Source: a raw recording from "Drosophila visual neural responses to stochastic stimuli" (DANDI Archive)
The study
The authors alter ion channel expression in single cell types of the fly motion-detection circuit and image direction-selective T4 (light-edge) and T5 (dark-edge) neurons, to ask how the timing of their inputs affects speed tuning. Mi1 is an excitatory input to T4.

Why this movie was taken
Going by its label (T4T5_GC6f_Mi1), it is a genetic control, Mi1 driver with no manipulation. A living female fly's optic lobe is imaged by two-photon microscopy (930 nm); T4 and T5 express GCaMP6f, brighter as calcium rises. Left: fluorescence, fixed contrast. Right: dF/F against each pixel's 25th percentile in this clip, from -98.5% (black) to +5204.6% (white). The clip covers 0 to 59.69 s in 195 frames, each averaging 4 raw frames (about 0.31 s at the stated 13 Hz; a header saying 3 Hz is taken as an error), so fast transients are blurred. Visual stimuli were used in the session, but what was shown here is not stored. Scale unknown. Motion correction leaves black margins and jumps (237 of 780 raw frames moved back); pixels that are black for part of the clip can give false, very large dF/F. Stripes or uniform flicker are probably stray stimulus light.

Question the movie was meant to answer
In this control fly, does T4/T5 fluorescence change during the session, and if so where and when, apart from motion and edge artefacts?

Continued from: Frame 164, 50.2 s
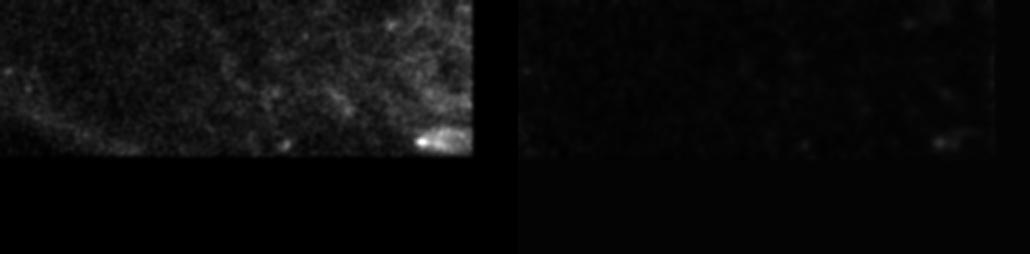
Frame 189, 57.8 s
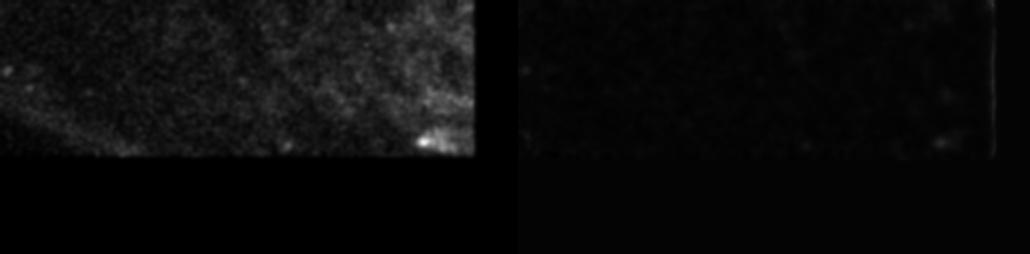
The T4/T5 neuropil stays near rest for over seven seconds, with no row of active processes advancing along a layer. A short oblique streak deeper in the mottled neuropil sharpens at 53.8 s and is indistinct by 57.8 s, a change of no more than a quarter, as flicker or a small focus shift would give. The diffuse background stays low until about 57 s, as under a steadily dark screen, so the quiet fits neurons that signal moving edges and not constant darkness.

The bright structure keeps its intense point throughout, including the displacement at 51.4 s, so this looks like a lasting, indicator-rich process. Its attached profile is mottled at 51.4 s, shows two diverging streaks with a darker gap at 55.4 and 56.6 s, and is blunter at 57.8 s. This fits neurites fanning from the point, though a rimmed cell body is not excluded. Its total signal falls by roughly a third to two fifths over these seconds, the same slow decline that followed its brightening near 24 to 27 s. Calcium settling in a large process or a depth drift could both do this. The strong dF/F line along the tissue's cut edge is a margin artefact.

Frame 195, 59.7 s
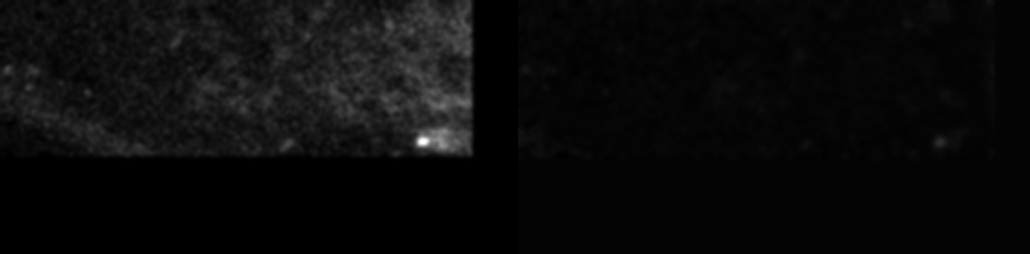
A fifth T4/T5 response begins between the faint band and the mottled neuropil, at the very place where the chain lit up at 11.1 s. A curved pair of joined beads reaches twice its resting level at 59.1 s and about 2.5 times at 59.4 s, when fainter beads beside it, toward the mottled neuropil, also light up. By 59.7 s it is down to 1.6 times. The intense point barely moves and the tissue stays in register, so sideways motion does not explain this. The puncta beside the faint band dim slightly at 59.4 s, so a brief depth shift is not excluded.

The background light begins to climb again at about 58 s, as before the responses at 10.8 and 34.8 s, so a light edge driving T4 is the likely cause. The same sites answered the first sequence but stayed near rest at 35.1 s, as expected if they prefer one direction and the stimulus has returned to it. The recording stops before any advance along the layer can be seen.

Over the minute, responses began near 10.8, 22.8, 34.8, 46.2 and 59.1 s, about every 12 s. Such regularity favours a repeating visual stimulus over spontaneous activity, although the stimulus itself is not recorded.

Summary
T4 and T5 neurons detect moving light and dark edges, respectively. From other work, their dendrites compare inputs from neighbouring columns that differ in timing, Mi1 being one excitatory input to T4. Calcium rises when they are driven, and GCaMP6f reports it.

For most of the minute the labelled neurites stayed near rest. Five brief responses stand out, about every 12 s. From 10.8 to 12.3 s a beaded row between the faint band and the mottled neuropil lit up five- to six-fold, and activity advanced to the field edge. From 22.8 to 24.0 s beads lit up in a broadly similar direction, and the last ones faded only by about 26.5 s. At 34.8–35.4 s a short row, and at 46.2–47.7 s a longer sequence, advanced the opposite way, toward the mottled neuropil. At 59.1–59.7 s the first row's site brightened again. A short streak at 7.4–9.5 s was a weaker change.

The brightest structure declined over the first 12 s, doubled from 23.4 to 27.1 s, rose by about half near 47–49 s, and declined slowly after each rise. Calcium and a shift of the optical plane both remain possible.

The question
Yes, probably. T4/T5 fluorescence changes briefly, in small groups of processes, at 10.8–12.3, 22.8–24.0, 34.8–35.4, 46.2–47.7 and 59.1–59.7 s. In the two clearest, the first and fourth, activity covered a third and nearly a quarter of the field's width while the tissue moved little, and jumps at 14.8, 17.8 and 21.5 s did not recreate the row. Depth changes may add detail, mainly at 24–27 and 47–48 s. The dF/F strips at the margins are artefact.

The regular spacing points to the stimulus. The diffuse background, probably stray screen light, rises near 10–13, 33–38 and after 57 s and falls near 25–28 and 47–49 s. It does so in step with five other control flies, and one of them (Tm3 driver) responded at the same five times. Light edges at the first, third and fifth responses and dark edges at the second and fourth would explain this. The stimulus itself is not recorded, so speed tuning cannot be judged, and one fly cannot show what Mi1 contributes.

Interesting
First, direction seems to select the sites. Sites of the first sequence answered again in the second and fifth responses, but little in the third and fourth, which shared other sites and ran the opposite way. The Tm3 control fly also reversed between its second and third responses. T4 and T5 cells with the same preferred direction end in the same lobula plate layer (PMC5582866), so light and dark edges moving one way should share sites. I am fairly confident of the reversal, less so that these are lobula plate terminals, and the lasting tissue shift at 26.8 s could have changed the plane. Stimulus timestamps, edges in four directions and a calcium-insensitive red marker would test this.

Second, light and dark responses may separate T4 from T5 without separate labels. The second sequence also engaged a branch in the mottled neuropil and a long thin neurite, perhaps T5 processes. Confidence is low, as each pairing was seen once or twice. Imaging T4-only and T5-only driver lines would test it.

Third, the brightest structure rose during the second and fourth responses, the likely dark edges, and decayed over many seconds. It could be a large process or cell body where calcium clears slowly, or a neurite bundle moved through focus when the fly moved. Confidence is low, because displacements came at about the same times. A z-stack and a red marker would separate these.

